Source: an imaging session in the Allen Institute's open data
# VIP interneurons in one mouse's medial visual cortex share a preference for back-to-front flow

When a screen full of dots slid from back to front past this resting mouse, her eye followed, her body rocked the running wheel by a few millimetres, and VIP interneurons switched on across visual cortex. The same dots sliding the other way did much less. Of 73 active VIP cells, 48 preferred back-to-front flow and only one preferred the reverse.

The direction is a surprise, because VIP cells in primary visual cortex are known for favouring the front-to-back motion that an animal sees when it runs forward. The twitch is a complication, because VIP cells also respond to movement. The evidence suggests that the two medial visual areas carry a real signal about the flow, while the weaker bias in primary visual cortex cannot be separated from the animal's reaction.

## The cells and the experiment

VIP cells are inhibitory neurons, named for the vasoactive intestinal peptide they contain. Other work shows that they mainly inhibit somatostatin interneurons, which in turn inhibit pyramidal cells and the VIP cells themselves. Active VIP cells can therefore release the local circuit from inhibition. Running excites them (Dipoppa et al., 2018, Neuron). In primary visual cortex (V1), faint gratings moving front-to-back also excite them, whereas high-contrast gratings suppress them (Millman et al., 2020, eLife).

In this Allen Institute OpenScope session, VIP cells of one adult female mouse carried the calcium indicator GCaMP6f. Four areas were imaged together, 9.5 times a second, each at two depths between 150 and 264 µm, in layer 2/3. There were 22 clear, active cell bodies in V1, 11 in the anterolateral area (AL), 18 in the anteromedial area (AM) and 22 in the posteromedial area (PM).

The head-fixed mouse watched 1,989 one-second displays of bright dots, half a second apart, with no task on record. A wide field of dots moved back-to-front, front-to-back or upward. A small patch of horizontally moving dots could appear alone or within that field, where it always opposed horizontal flow. Blocks of trials varied dot speed, density, patch size and coherence, the fraction of dots moving together. The direction names are inferred from the usual layout of the rig, with one screen facing the right eye.

The mouse ran only 5% of the time, and the visual results come from trials without running. A response is the percentage change in fluorescence 0.3 to 1 s after the dots appear, relative to just before. Activity was still decaying from the previous display, so small negative responses need not mean inhibition. Differences between responses are in percentage points, with standard errors across trials. Screen light reaching the microscope confirmed stimulus timing to about 20 ms, and was subtracted along with the background glow of the tissue.

## 1. Nearly every direction-selective cell prefers the same direction

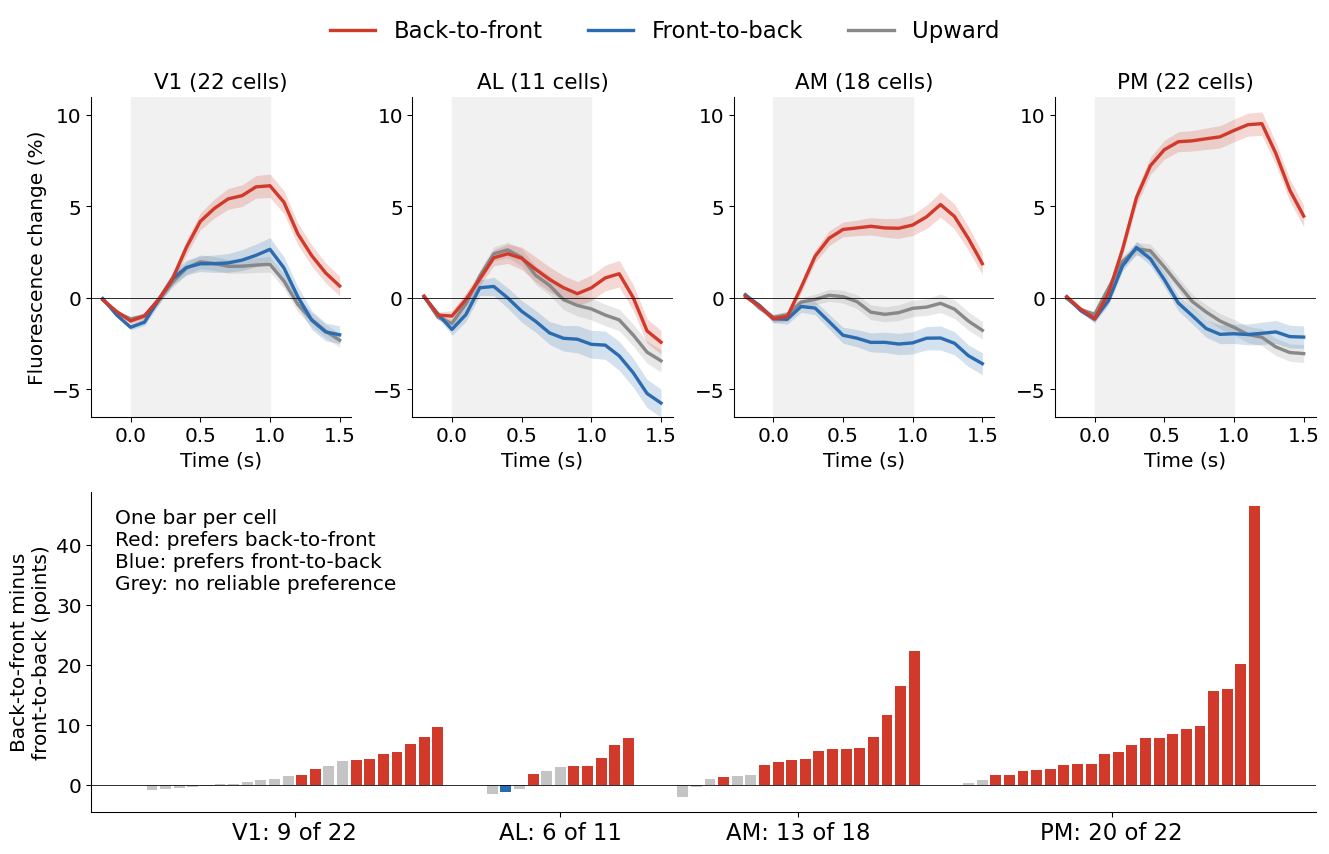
The upper panels show each area's mean response to fully coherent flow, with or without a small patch, and the display period is shaded. PM cells brightened by 8.1% for back-to-front flow and changed by −0.1% for front-to-back flow, over about 200 trials of each. AM cells rose by 3.6% and fell by 2.0%, though half of that fall came before the dots appeared. V1 cells responded to all three directions, with a smaller bias of 4.5% against 1.9%. AL cells changed little, and responded as much to upward as to back-to-front flow.

The back-to-front preference was reliable in 20 of 22 PM cells, 13 of 18 AM cells, 6 of 11 AL cells and 9 of 22 V1 cells. Of these 48 cells, 36 also preferred it to upward flow, the only other direction shown. With direction labels shuffled, no more than four cells ever appeared selective. The cells agreed in sign but differed greatly in strength: the median PM cell had a bias of 5 points, and the strongest had 46.

The PM bias stayed between 7.5 and 8.9 points across all four blocks, spanning 50 minutes. It was about seven times larger in cell bodies than in the surrounding tissue. Small active structures, mostly dendrites and axons, shared it, with 42 of 102 preferring back-to-front flow and one the reverse. None of 354 inactive fluorescent spots shared it, which argues against movement of the brain under the microscope.

Visual cortical neurons in general have highly mixed direction preferences for such dots (Sit and Goard, 2020, Nature Communications). A VIP cell that pooled its neighbours at random should therefore be nearly untuned. Agreement this complete suggests a common, biased input.

## 2. The same flow moves the mouse, which explains only part of the signal

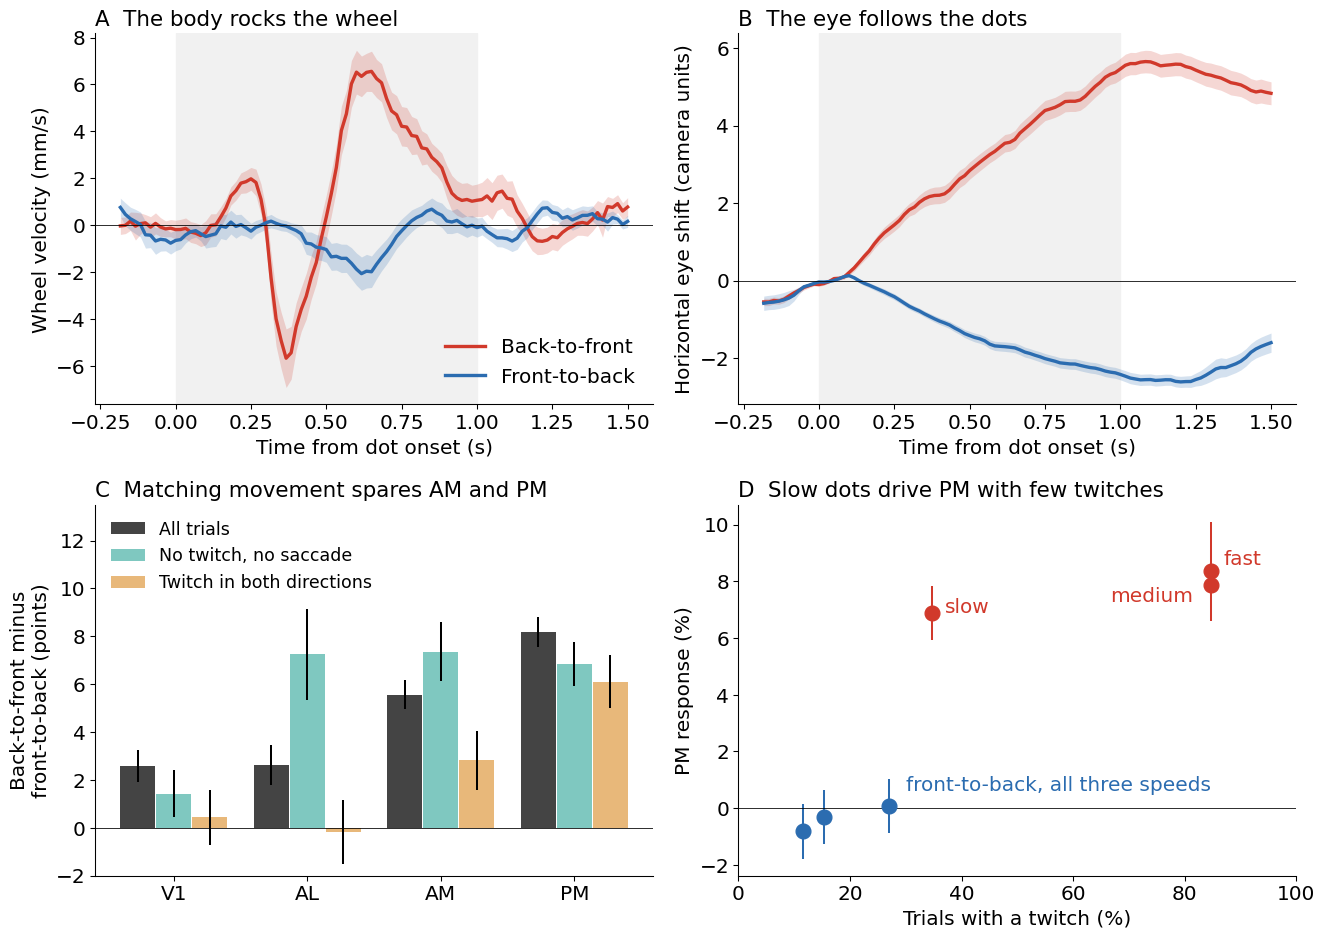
Back-to-front flow evoked a stereotyped twitch (panel A). After a faint forward nudge, the wheel rolled backward at about 0.35 s and forward at about 0.6 s, travelling roughly 6 mm in all. With dots of at least standard speed and density, the wheel moved on 85% of back-to-front trials, against 22% of front-to-back trials and 25% of upward trials. The twitch did not habituate, occurring on 69% of such trials in the first block and 97% in the last.

Saccades, the quick jumps that reset the eye, occurred on 48% of back-to-front trials and 5% of front-to-back trials. Leaving these aside, the eye tracked both horizontal directions, but about twice as far for back-to-front flow (panel B). This fits the known bias of the optokinetic reflex, which stabilises the retinal image, towards motion from the temple to the nose. The pupil also narrowed less, ending the display wider by 4% of its usual diameter, a gap that doubled over the next half second.

Small movements can masquerade as sensory responses in visual cortex, as has been shown for sounds (Bimbard et al., 2023, Nature Neuroscience). They did matter here. When the mouse happened to twitch during other displays, VIP activity rose by 2 to 3 points in V1, AM and PM.

Yet the medial areas kept their preference when movement was matched (panel C). On the 38 back-to-front trials with neither twitch nor saccade, most with slow or sparse dots, the bias was still 6.8 ± 0.9 points in PM and 7.4 ± 1.2 in AM. When both directions were accompanied by a twitch, it was 6.1 in PM and a reduced 2.8 in AM. Slow dots gave a further test (panel D). They cut the twitch rate from 85% to 35%, but left a PM bias of 7.2 points, compared with 7.8 at standard speed.

Allowing for wheel movement, saccades and pupil size together left about two thirds of the PM bias and most of the AM bias. It left none in V1 (−0.2 ± 0.9 points). However, V1 kept 2.4 ± 1.2 points on still trials once the dots were matched, so it may have a small visual bias too. The AL bias was inconsistent, large on still trials and absent on twitch trials.

AM and PM cells therefore probably sum a flow signal and a more widespread movement signal. A brace of the body too slight to count as a twitch could still contribute to what looks visual.

## 3. Direction appears in the medial areas before V1

PM cells began responding to dots of any direction within about 0.1 s. The directions then separated, and for the non-preferred ones activity fell back to baseline while the dots were still moving. The difference between the horizontal directions reached a fifth of its peak at 0.21 s in AM, 0.27 s in PM and 0.37 s in V1, and was too noisy to time in AL. V1 trailed AM by 0.16 s (95% interval 0.08 to 0.25 s) and PM by 0.10 s (0.03 to 0.18 s). By half of the peak, only AM was still clearly ahead.

By the first measure the eye diverged at 0.19 s and the wheel at 0.25 s. Calcium signals lag spikes, but nothing here shows VIP cells leading the behaviour. The order does make it unlikely that the V1 VIP cells received the bias first. Their late signal fits feedback or arousal.

Individual cells reached half their peak bias mostly between 0.3 and 0.6 s. Their order was moderately repeatable between halves of the trials (rank correlation about 0.5), so some cells consistently rise faster than others.

Ten cells, six of them in AM, also brightened when back-to-front flow stopped. This offset response averaged 4.3 points, against 1.4 after the opposite flow. A simple rebound from inhibition is unlikely, because these cells had been more active during back-to-front flow than its opposite. They may mark the end of the motion or of eye tracking.

## 4. The bias needs coherent flow and grows with its size

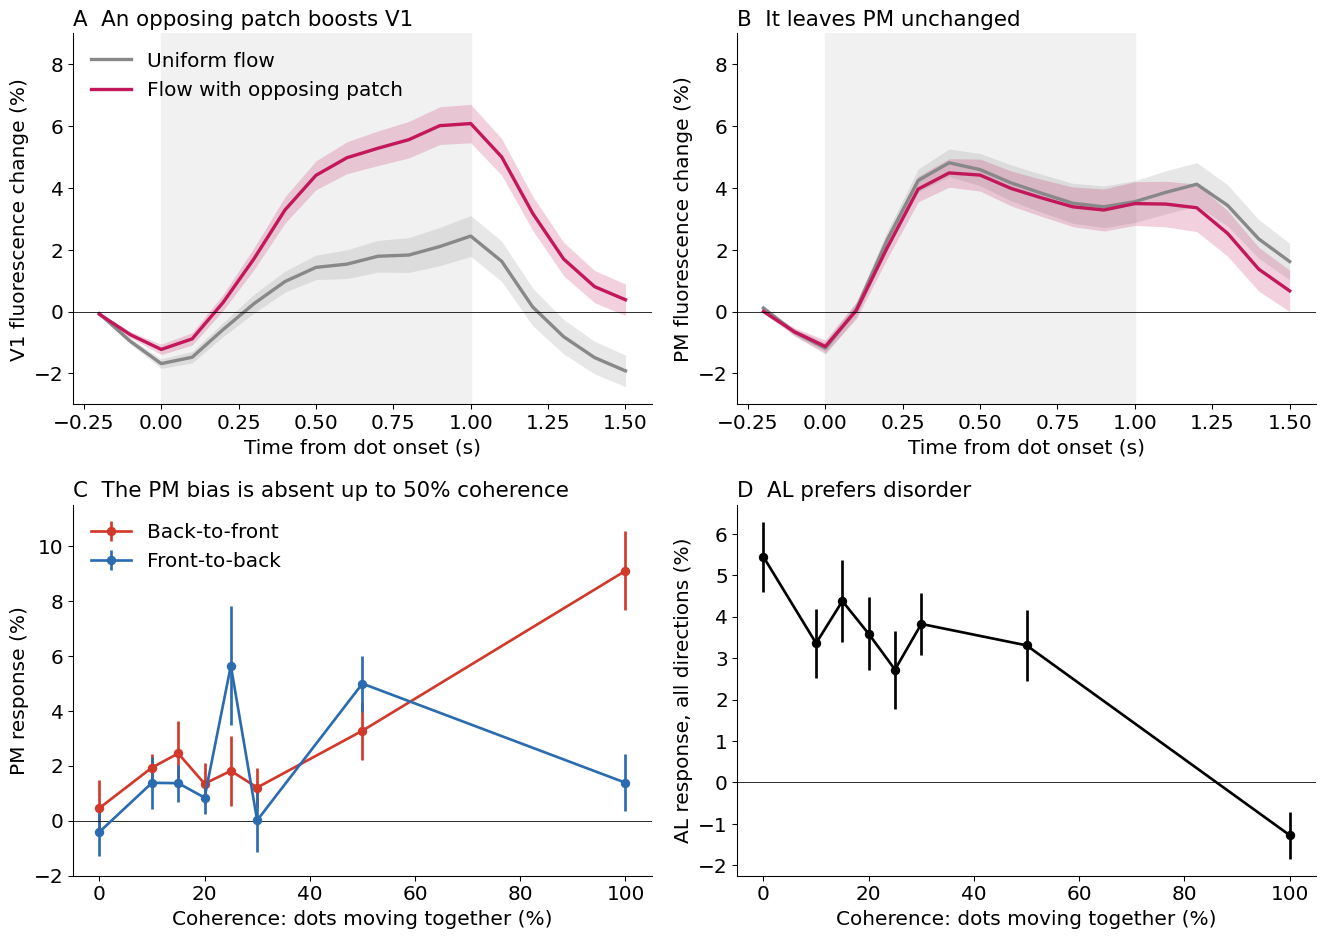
The preference was missing from weakly coherent flow (panel C). Between 10% and 50% coherence, the PM bias averaged −0.3 ± 0.7 points, and no single cell in any area distinguished the directions. AL as a group even leaned the opposite way, by 2.9 ± 0.9 points. At full coherence in the same block the PM bias was 7.7 ± 1.8. No level between 50% and 100% was shown.

The weaker motion was visible to the mouse. At 50% coherence her eye tracked the dots with about two thirds of its full strength. The twitch behaved like the VIP cells and was no commoner for one direction than the other (36% and 38% of trials). Slow eye tracking by itself is thus a poor explanation of the VIP signal.

Size acted more gradually. With a coherent patch alone, the PM bias was −1.3 ± 1.6 points for the smallest patch and 2.2 ± 1.0 for the standard one, too weak to show in any single cell. It was 5.0 ± 3.1 at 1.5 times the standard diameter and 9.4 ± 2.4 at 2.3 times. That largest patch also brought back the twitch and a bias in V1 (8.8 ± 2.2), though not in AM. The non-standard sizes rest on only about 13 trials per direction.

The steep dependence on coherence could arise from mutual inhibition between VIP and somatostatin cells, with VIP cells taking over only when their drive is strong enough. It could equally be inherited from an upstream detector that sums motion over a wide region and also triggers the twitch.

## 5. V1 cells respond to a small patch that breaks the flow

Adding a small patch of opposing motion to horizontal flow raised the V1 response from 1.5% to 4.7% (panel A of the same figure). The gain was 2 to 3 points however the baseline was defined, and it appeared for both background directions. Eight of 22 V1 cells showed it individually, as did two AL cells, but none of the 40 cells in AM and PM (panel B).

Movement does not explain this effect. The mouse twitched on 48% of trials with the patch and 49% without it. Nor did the small patch excite V1 on its own, when the mean response was −0.9%.

One possible mechanism is a release from surround suppression. Uniform motion should recruit somatostatin cells strongly, holding VIP cells down, and a local conflict should weaken that hold. VIP cells could then help a moving object stand out from its background.

Opposing motion may not be essential. A small patch moving at right angles to upward flow added only 1.0 ± 0.8 points, but one within nearly incoherent dots added 1 to 2 points, so its edge may contribute. A patch moving with the flow was never shown.

Nor is the effect unique to V1. The largest patch, whether it opposed or crossed the flow, added 5.4 ± 1.1 points in V1, 7.8 ± 1.8 in AL and 4.3 ± 1.0 in PM. The small patch may simply have missed the PM cells' receptive fields, which are unknown.

## 6. AL cells prefer disorder

AL cells responded by 4.4% to dots with 15% coherence or less, and by −1.3% to fully coherent dots (panel D). The drop appeared for all three directions and survived allowance for movement and pupil size. Six of the 11 cells showed it individually, including all four at the deeper level. Coherent dots drove AL cells when they moved slowly (4.3%) but not when they moved fast (−0.4%).

This is unexpected because AL, like AM and PM, is among the areas most responsive to coherent motion (Sit and Goard, 2020). One explanation is that fast, coherent motion drives the local pyramidal cells so well that they recruit somatostatin cells and suppress VIP cells. Disordered dots would then act in AL as faint gratings do in V1, as a weak stimulus that engages disinhibition. With 11 cells from one site, this is a lead and no more.

## 7. Running lifts most cells, and patch-preferring cells least

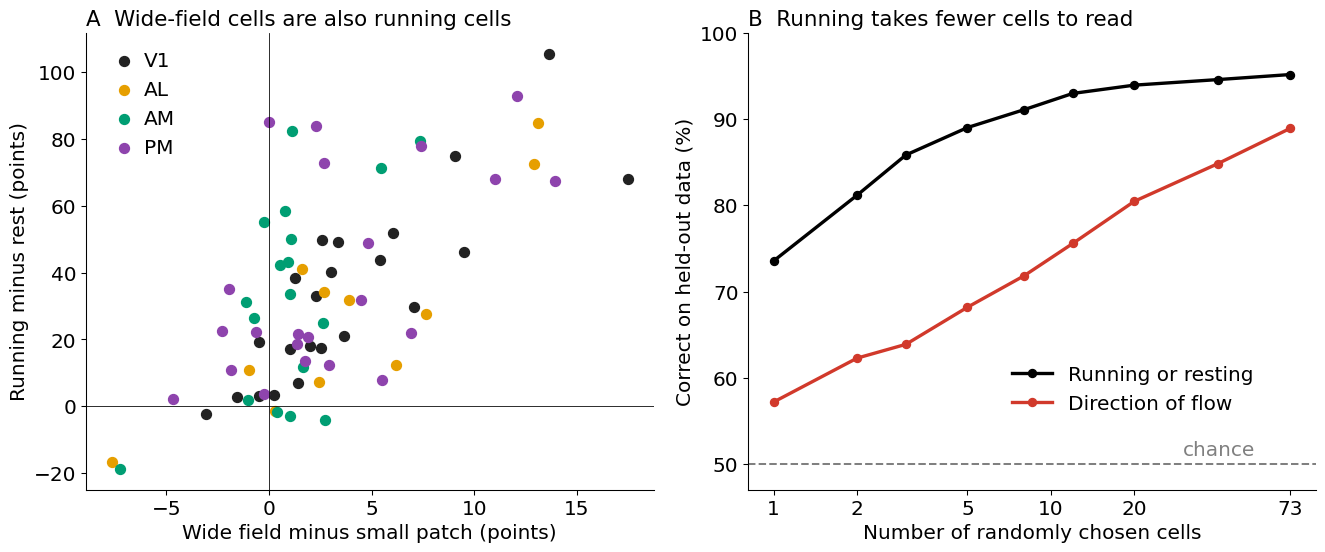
Running, with the arousal that accompanies it, raised activity in 63 of the 73 cells and lowered it in four. The median change was 30 points, almost four times the mean PM response to its best direction. The four areas were affected about equally. Individual cells ranged from −19 to +105 points and kept their rank between early and late bouts (rank correlation 0.86).

A cell's visual preference at rest predicted its response to running (panel A). The 46 cells that preferred the wide field to a small patch on a dark screen gained a median of 33 points during running. The 11 cells that preferred the patch gained only 3, and they included three of the four cells that running suppressed. Across all cells the correlation was 0.56, or 0.36 after allowing for the size of each cell's signals.

The cells formed a continuum, with no gap between the groups. Its ends may hold different VIP subtypes. Alternatively, the patch-preferring cells may be inhibited by the majority whenever it is active, whatever the cause. The wide field was also brighter than the patch, so the relevant feature could be light or size.

Running and direction preference were more loosely related, with a correlation of 0.24 after the same allowance. Running excited 18 of the 25 cells that had no back-to-front preference. Only 13 coherent trials per direction fell during running, too few to tell how running alters direction tuning.

## 8. A few cells report running, while direction is concentrated in PM and AM

On held-out data, one randomly chosen cell distinguished a second of running from a second of rest 74% of the time, where chance is 50% (panel B). Five cells reached 89% and all 73 reached 95%. Telling the two horizontal flows apart took more cells: one gave 57%, five gave 68%, twenty about 80% and all of them 89%.

Which cells were read mattered greatly. Ten PM cells gave 79% and ten AM cells 75%, against 62% for ten cells in V1 or AL. The best PM cell, picked after the fact, reached 87% alone. The wheel by itself gave 78%, so part of this performance reflects the animal's reaction. On trials without a twitch or saccade, the population recognised 66% of back-to-front displays and 98% of front-to-back ones.

Running is thus broadcast redundantly, as expected of a shared neuromodulatory input. Direction is carried unevenly, with a few strongly driven medial cells standing out from many weakly driven ones.

## What the circuit may be doing

In this one mouse, VIP cells shared a running signal across four areas but differed in what they saw. V1 cells responded to a small patch within the flow, AL cells to disordered or slow motion, and AM and PM cells to coherent back-to-front flow. Each area was sampled at one site, so some of these differences could reflect position in the visual field.

The medial preference need not contradict the front-to-back preference reported by Millman and colleagues. Theirs appeared in V1 with faint gratings, mainly during running, whereas the firm result here concerns other areas, bright dots and rest. The source of the bias is unknown. Cortical neurons that project to the brainstem's optokinetic nuclei prefer the same direction, but they are concentrated in V1 and posterior areas and are sparse in AM and PM (Liu et al., 2023, Nature Communications).

My guess is that the medial cells signal unintended self-motion. For a resting animal, a scene sliding forward past one eye suggests that she is slipping backward or being turned, and the twitch looks like a postural correction. VIP cells would then disinhibit medial visual cortex just when vision is needed to steady the body. If so, their response should weaken when the mouse produces the same flow herself.

